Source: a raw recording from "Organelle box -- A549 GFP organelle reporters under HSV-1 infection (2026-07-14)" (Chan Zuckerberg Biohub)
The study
Live A549 human lung adenocarcinoma cells, each well carrying one GFP-tagged organelle marker, are left uninfected or given mCherry-tagged herpes simplex virus 1 (HSV-1) at MOI 3 and imaged on a spinning-disk confocal.

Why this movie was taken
It is one of 32 infected fields (wells C2, D2) filmed with this marker, alongside 18 uninfected fields (A2, B2), as part of a collection pairing organelle reporters with infection. It was not chosen for what it shows. Top left: GFP, labelled EDC4 (P-bodies) by the archive; this name is doubtful, as the pattern matches ATG101 (autophagosome formation sites) on other plates and two lines may have been swapped. Top right: label-free phase, one plane. Bottom left: the virus's mCherry, which fills infected cells, one plane. Bottom right: Hoechst (DNA), one plane. Six frames at 0, 3, 6, 9, 12 and 15 h after virus was added; 0.351 µm per pixel. GFP is a maximum projection that may not span the full cell depth. Fluorescence is shown at gamma 0.7 with fixed contrast; bright parts can saturate. Bleaching, drift and focus are uncorrected, and cells can move, divide or detach unseen between frames.

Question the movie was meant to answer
Do the GFP pattern, cell shape, nuclei and viral mCherry signal change over 15 h after virus is added, and if so when and in which cells?

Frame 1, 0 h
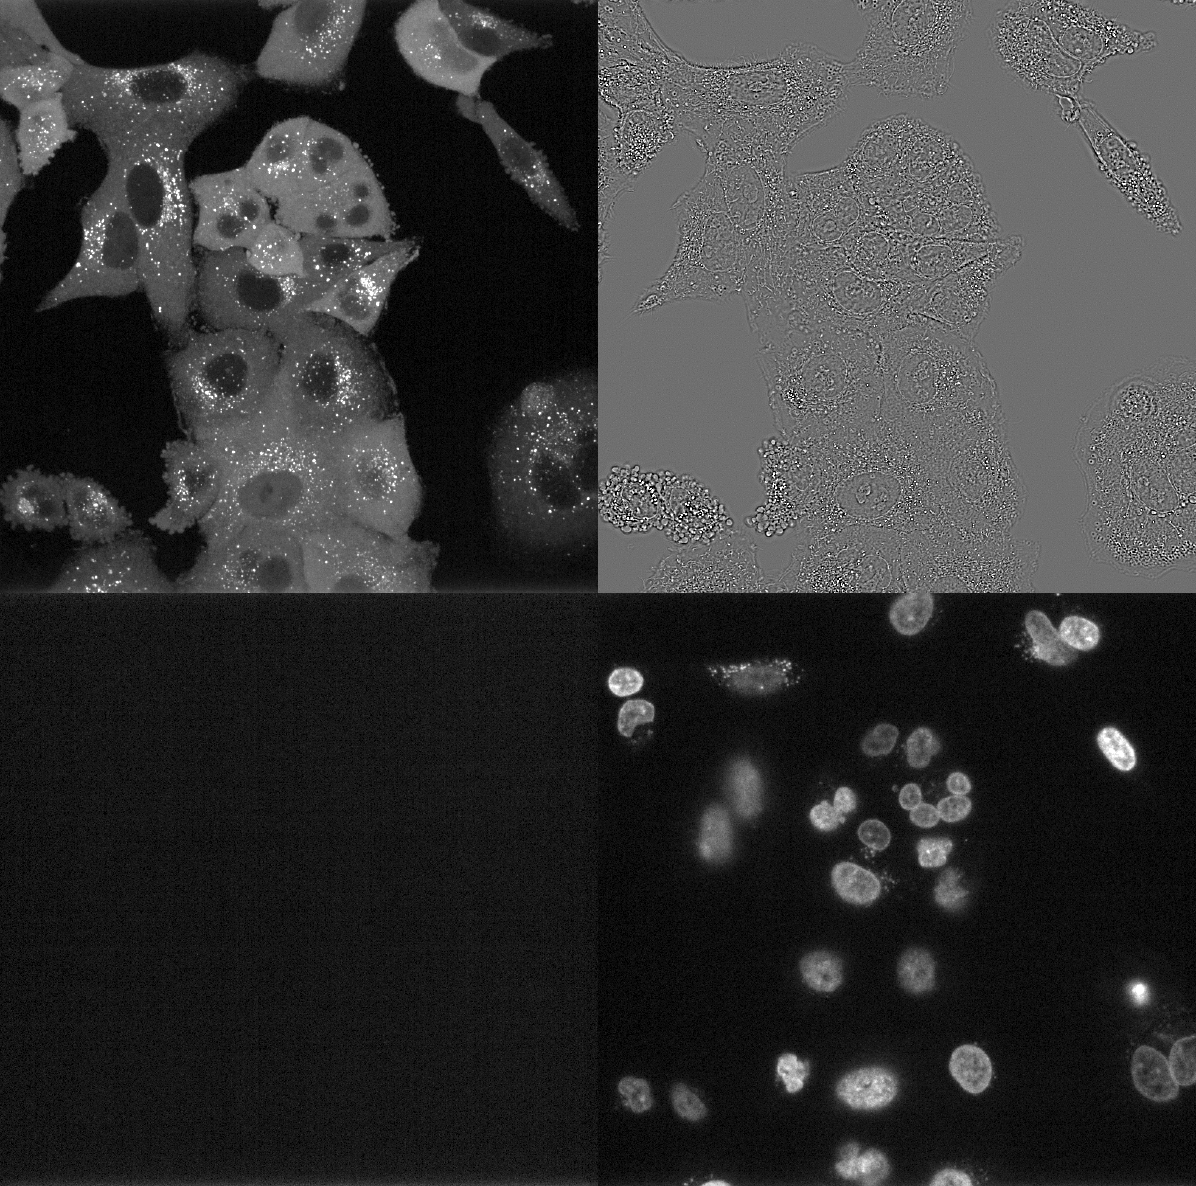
These A549 lung epithelial cells are at the start of an HSV-1 challenge, with no reporter expression yet from the virus: mCherry is at background in every cell. That fits time zero, since HSV-1 must first fuse with the cell, send its capsid along microtubules to a nuclear pore and release its DNA for transcription in the nucleus.

The GFP marker sits in many small cytoplasmic puncta, often crowded beside the nucleus, over a diffuse cytosolic pool that is mostly excluded from nuclei. If it is EDC4, the puncta are P-bodies, where mRNA-decapping factors condense; if ATG101, they are sites where the ULK1 complex starts autophagosomes. Either would be informative, because in other work HSV-1 degrades host mRNA through its vhs protein (PMC6096803) and restrains autophagy through ICP34.5 and, in non-neuronal cells, mainly Us3 (PMC9655901).

The population is already uneven. Most cells are spread and in contact, with intact Hoechst-stained nuclei, but several in the central island carry multiple small or lobed nuclei, probably from earlier failed divisions. A few cells toward the lower left are strongly blebbed, and one compact, intensely stained nucleus beside the large cell at the right edge suggests a dying cell. Uninfected fields also hold multinucleate and blebbed cells and compact bright nuclei at this time, so these are features of the culture. Blebbing alone does not show that a cell is dying.

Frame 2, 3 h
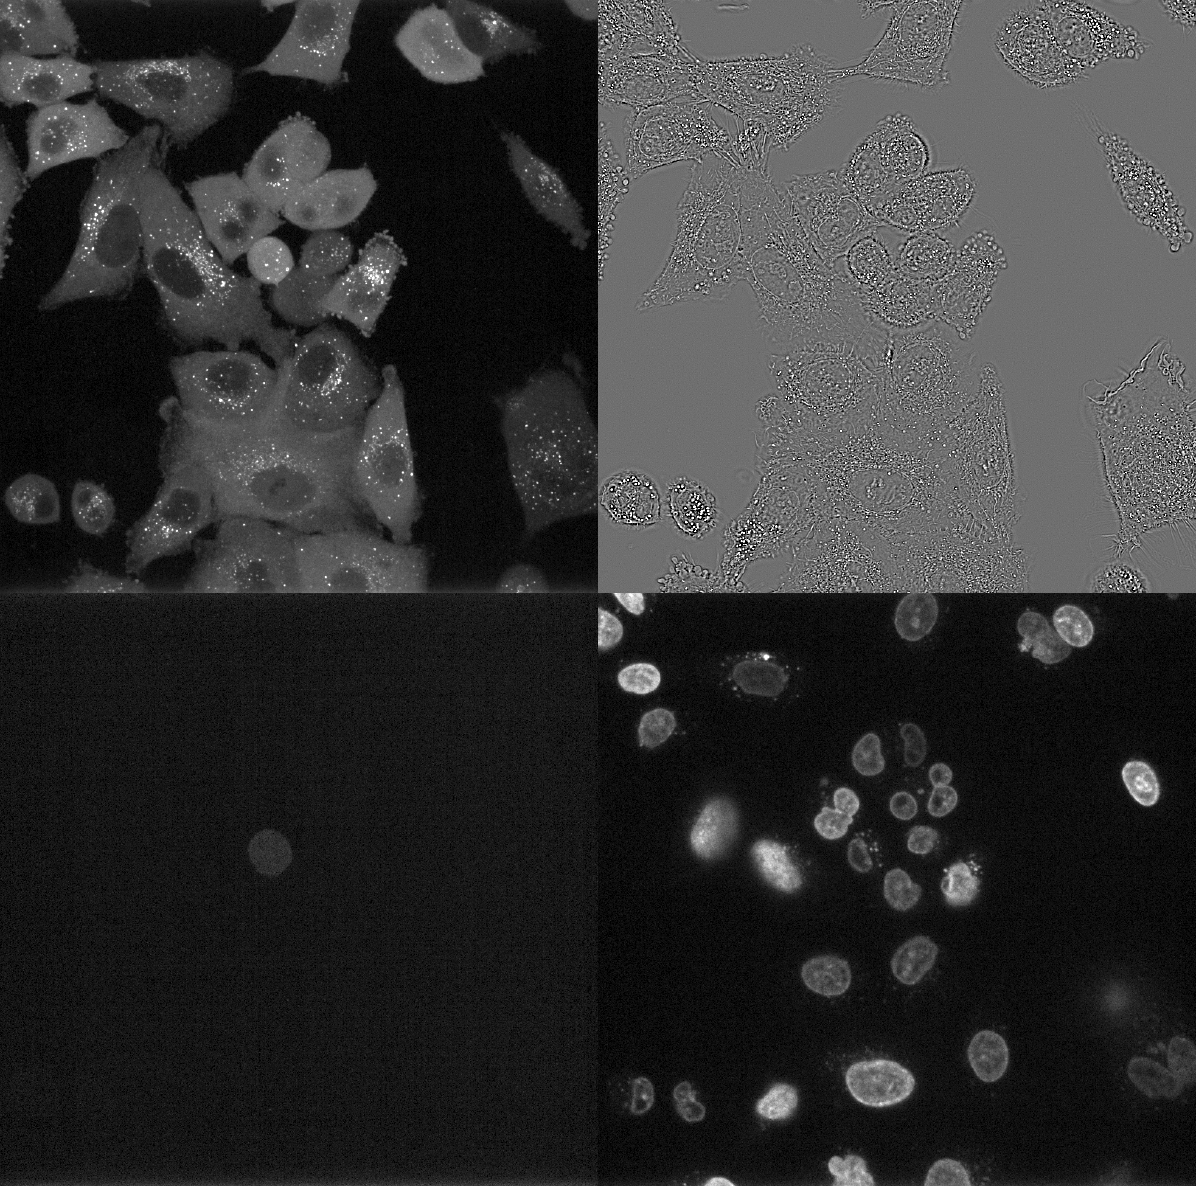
The infected culture begins to retract while viral gene expression is detectable in just one cell. That small cell, in the multinucleate island, has rounded up and shows faint mCherry filling it; its nucleus is dim with a brighter rim. Its GFP is still partly punctate, with about as many puncta as before, so early expression has not dissolved them.

Its neighbours, still mCherry-negative, have pulled in their edges and opened gaps, and cell cover falls slightly (59 to 55% of the field). Uninfected fields spread over the same interval, so the retraction is probably linked to virus exposure and begins before the reporter can be detected. Several of these neighbours show roughly half their earlier puncta or fewer, although rounding thickens a cell and can hide puncta. Most spread cells elsewhere keep theirs. They may be uninfected or at an earlier stage, as onset of HSV-1 expression can differ by more than 3 h between cells (PMC5671993).

In the two lower-left cells and in the island, some mCherry-negative nuclei have dark pockets or paler interiors. This could be the first displacement of chromatin, though nucleoli and focus can look similar. One lower-left blebbed cell has re-spread, and two have rounded up with fewer blebs, so that blebbing was at least partly reversible.

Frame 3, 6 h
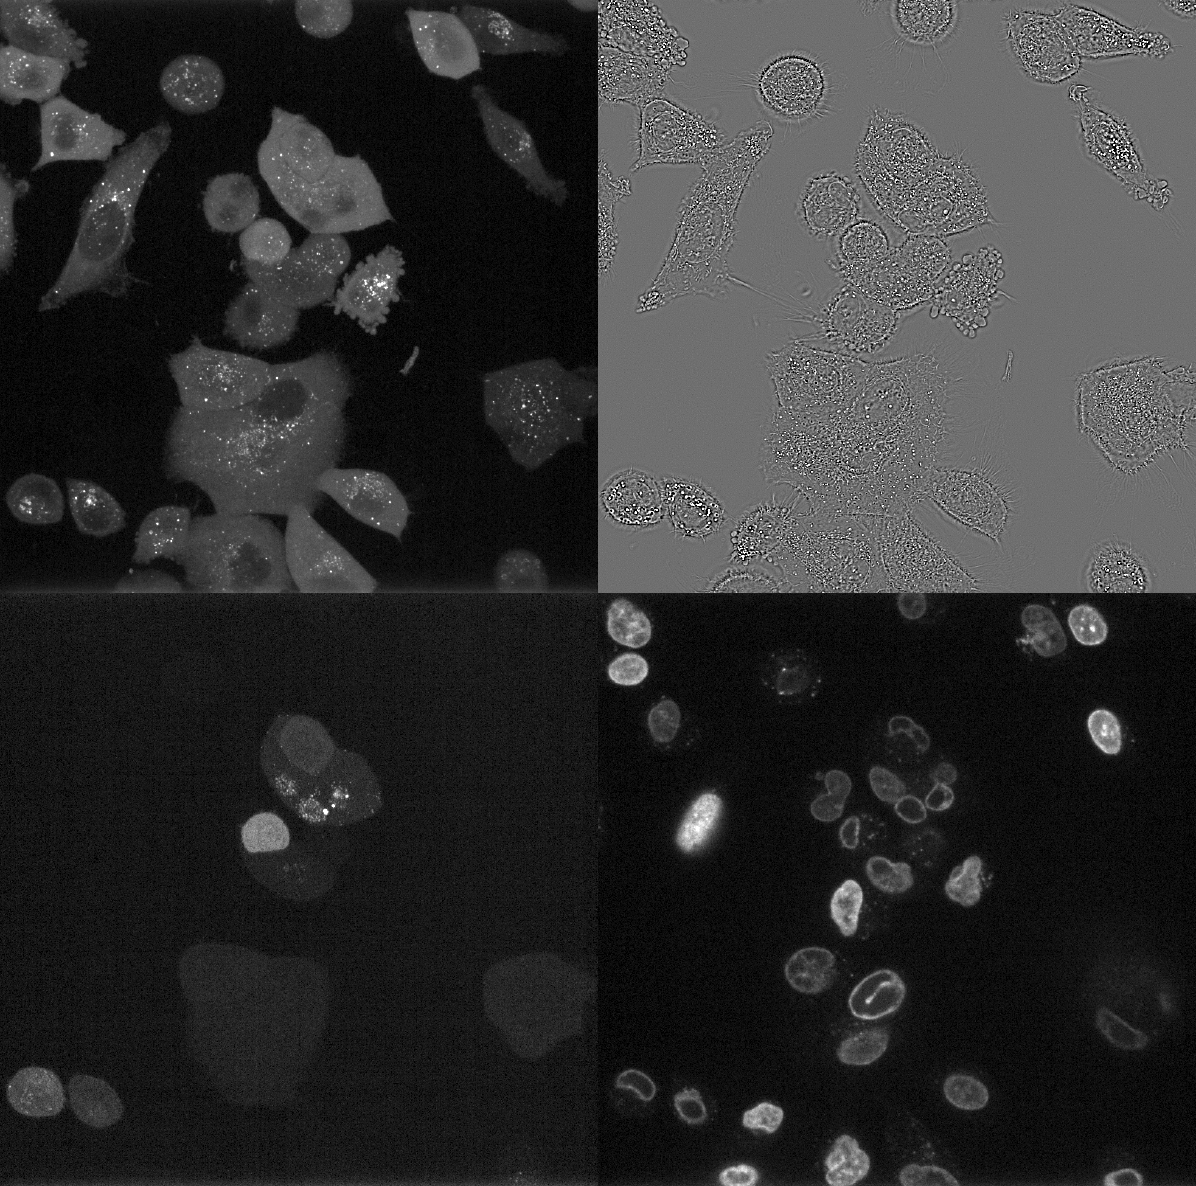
The cells retract sharply as HSV-1 expression spreads from one cell to several. Cell cover falls from 55 to 42%, the largest drop so far, while uninfected fields keep spreading. The spread cell between the elongated cell and the island has left its place, and a rounded cell with a similarly bright nucleus now sits at the island's lower edge; it is probably the same cell, pulled in.

The first positive cell has brightened, and mCherry now appears in the adjoining upper pair, a neighbour below, the two rounded cells at lower left, and faintly in the large lower cells and the big cell at the right edge. A newly rounded cell near the top is barely above background and keeps its puncta, as do the lower-left and large positive cells, so neither rounding nor infection always removes them.

Several nuclei in these cells now have a Hoechst rim around a dark interior, and one in the lower cluster also has a bright internal bar. Growing viral replication compartments, which push host chromatin to the nuclear edge in other HSV-1 work (PMC6832731), would probably explain this. In the lower cell of the upper pair, many small mCherry dots lie inside the nuclei. They may be sites where a viral product gathers or aggregates.

Two large lower cells that were separate at 3 h now share one outline, with two nuclei and a common cluster of puncta, possibly by fusion.

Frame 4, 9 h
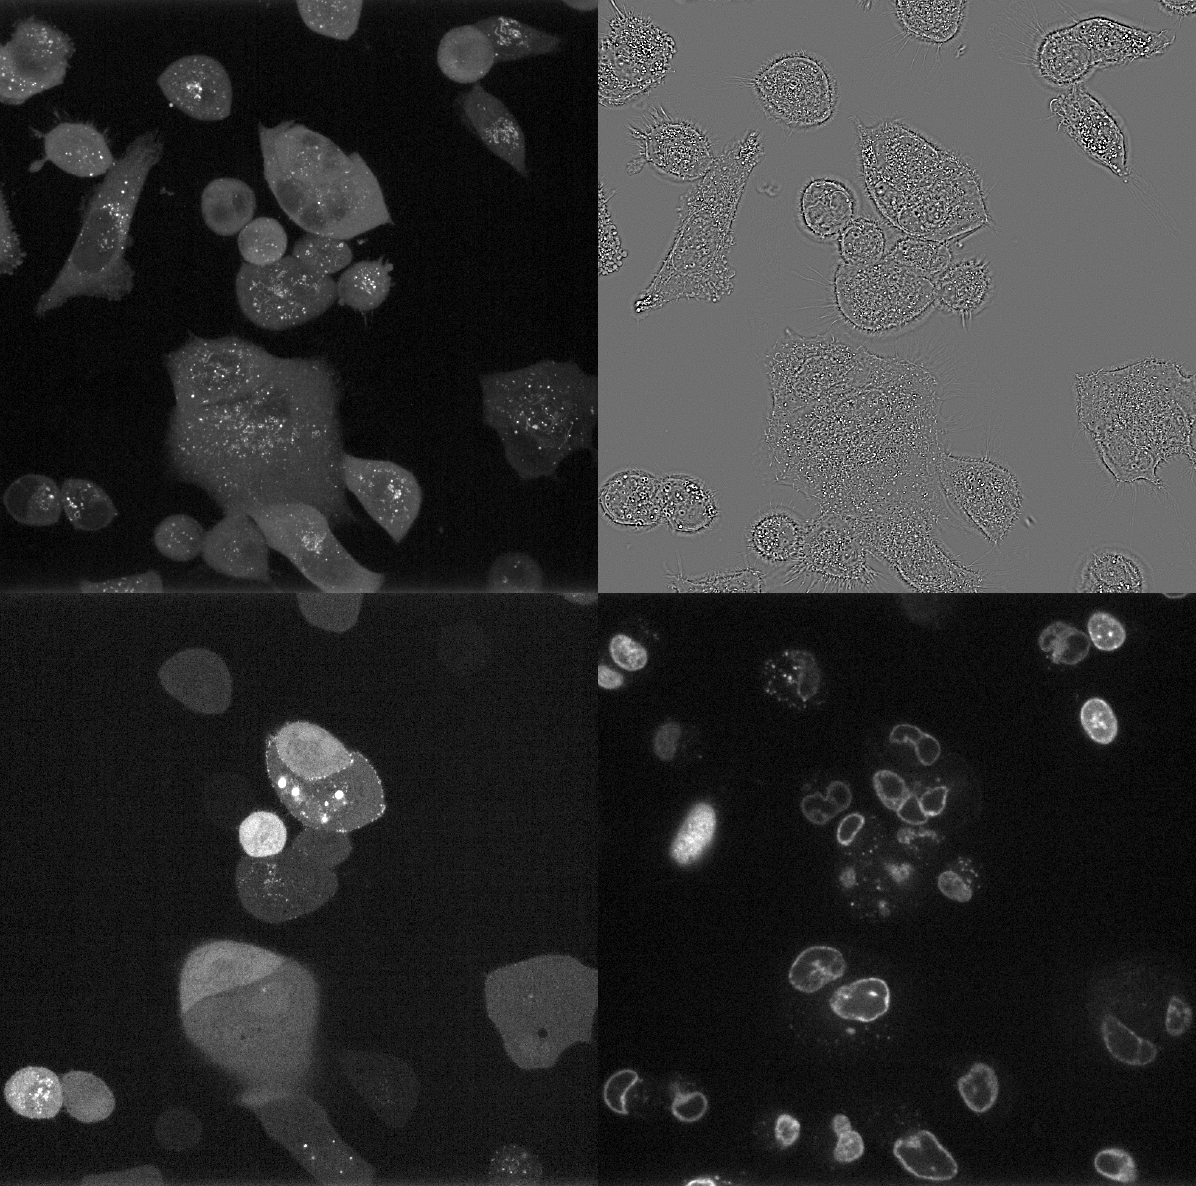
Viral expression is now intensifying within cells and extending through most of the field. Every earlier positive has brightened, the large lower pair most obviously, and the pear-shaped upper cell, a top-edge cell and several lower cells are now clearly positive. This staggering may reflect differing entry times or viral doses, or spread between cells. Cell retraction has nearly stopped.

Chromatin is still moving to the nuclear edge: hollow Hoechst rims now appear in most infected cells, including the lobed nucleus of a barely mCherry-positive rounded cell. Expanding replication compartments remain the likeliest cause. The mCherry-negative elongated cell and two upper-right cells keep filled nuclei and puncta.

GFP puncta persist or cluster beside nuclei in many positive cells, and more are visible in the central cluster, so infection does not simply abolish them. A newly rounded, faintly positive upper-right cell is diffuse.

In the lower cell of the upper pair, the many small mCherry dots inside the nuclei have given way to a few large bodies, probably by merging, still mostly within the Hoechst rims; tiny spots line the cell margin, at free edges as well as contacts. The nuclear bodies could be viral assembly sites or aggregates of tagged protein.

The central cell and the rounded, mCherry-negative cell below it now share one outline, with even mCherry throughout and mCherry and GFP spots between their nuclei. Fusion would explain this, though overlap cannot be excluded.

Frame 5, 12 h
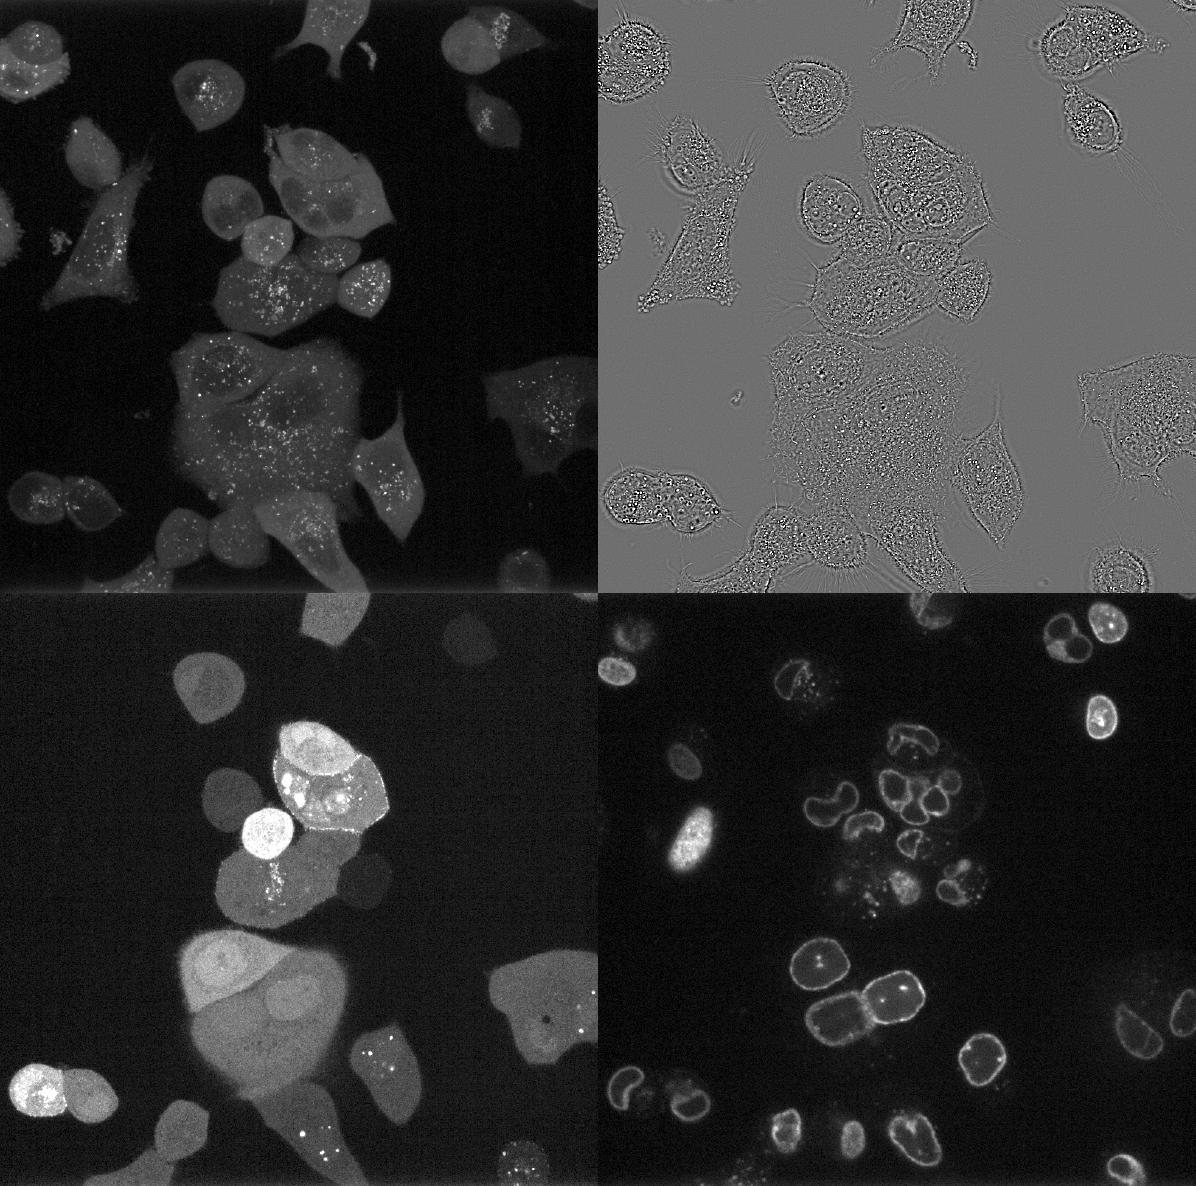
Infection is deepening in cells already expressing viral genes, and at least one more cell starts. The large lower pair brightens, and mCherry now picks out their nuclei, about 10–30% brighter than the cytoplasm. Their Hoechst rims have become rounder and smoother around nearly empty interiors with a few bright spots, and the upper one covers about 320 µm², up from about 230 µm² at 6 h. Swelling after chromatin has moved outward fits other HSV-1 work, where nuclear volume rises by 12 h (PMC6832731). The rounded cell beside the first positive has brightened more than threefold, and the small cell at the cluster's right edge is newly, faintly positive. The elongated left cell remains negative, with a filled nucleus and puncta.

mCherry spots in the lower-right and right-edge cells lie inside their hollow nuclei, as in the upper pair, so they probably mark a stage of viral nuclear activity or aggregation of a tagged protein. In the central cell most spots lie instead between and beside the nuclei, in the region where GFP puncta cluster but without matching them one for one; this may be a perinuclear trafficking or assembly area. The upper cell's marginal spots now form a nearly continuous line along contacts and free edges.

Several positive cells have spread again, including the top-edge cell, so rounding is not terminal. The merged central cell still has one outline and even mCherry, which supports fusion; a third cell at its right keeps a visible border.

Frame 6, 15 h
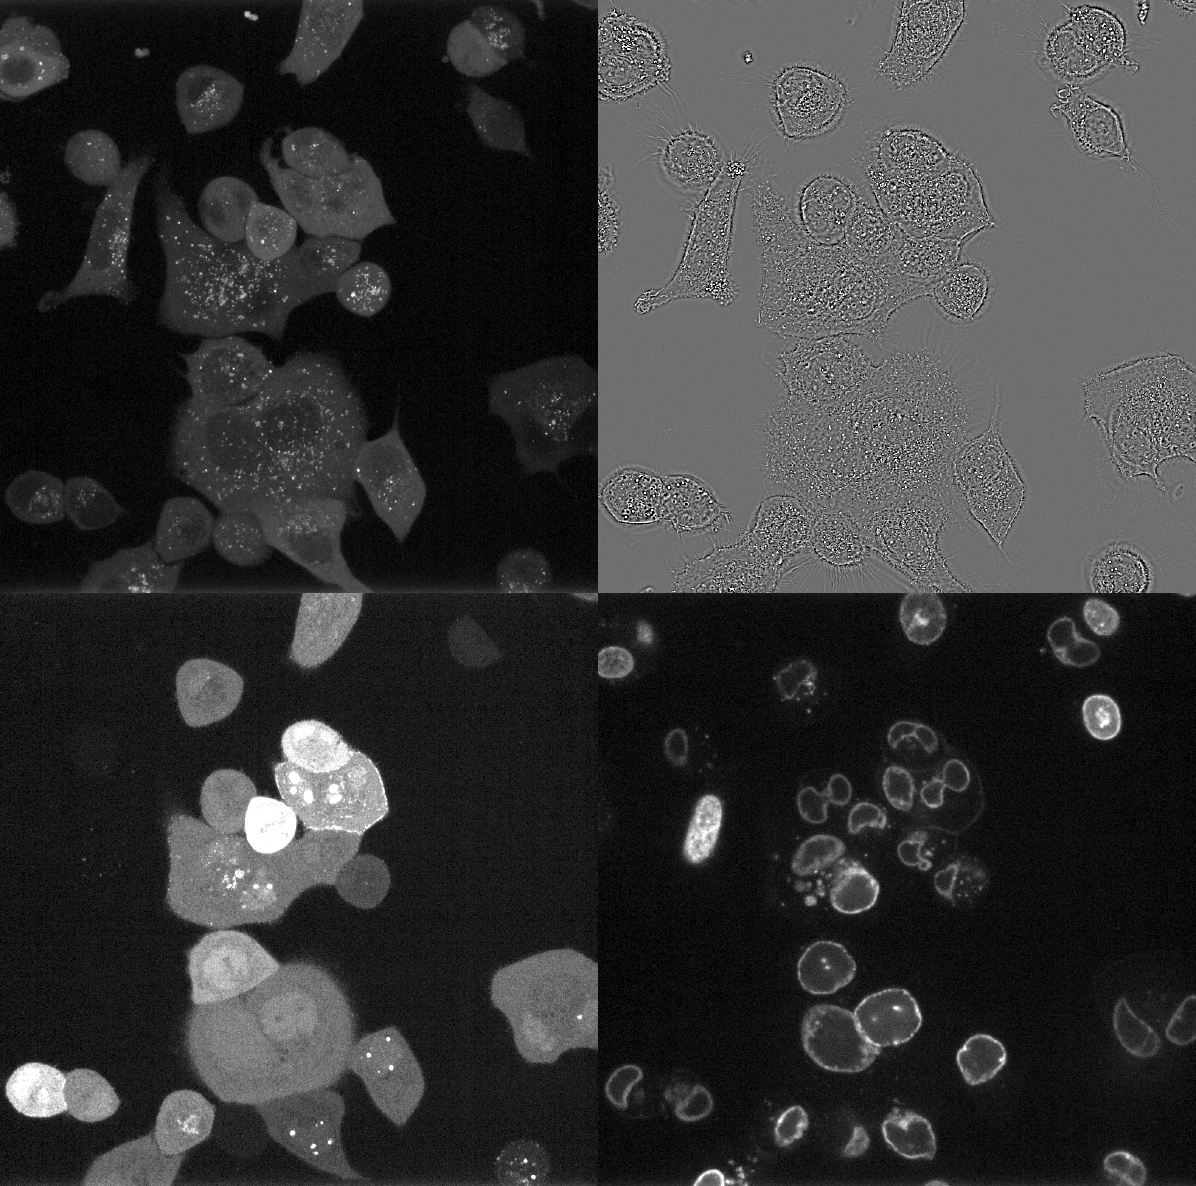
Infection is still advancing at 15 h, mainly within cells already expressing viral genes, and no infected cell has visibly burst. The central cell has spread widely leftward, into the gap opened by earlier retraction, so it keeps its motility and adhesion. It behaves as one cell, with two large nuclei in one evenly mCherry-filled cytoplasm, which strengthens the case for fusion. Its larger nucleus is now clearly hollow, probably from replication-compartment growth, although flattening may also have brought both nuclei into the plane. mCherry spots lie inside that nucleus and in coarse clusters between the two, while its GFP puncta remain abundant.

In the large lower pair mCherry has nearly plateaued, yet the joined hollow nuclei are still swelling, their combined section growing from about 700 to 870 µm². The late cells beside the first positive and at the cluster's edge have brightened, and a small rounded lower cell has just become positive. The mCherry line persists along the upper cell's margin, at contacts and free edges.

The rounded cell above the elongated one now has a dim, hollow nucleus with mCherry barely above background, so chromatin displacement may precede readily detectable reporter. An mCherry-negative upper-right cell has lost its clustered puncta and much of its diffuse GFP, possibly early infection. The elongated cell retains a filled nucleus and puncta, and is probably uninfected or delayed; a few tiny mCherry specks now lie over it, which could be virus particles, vesicles or debris.

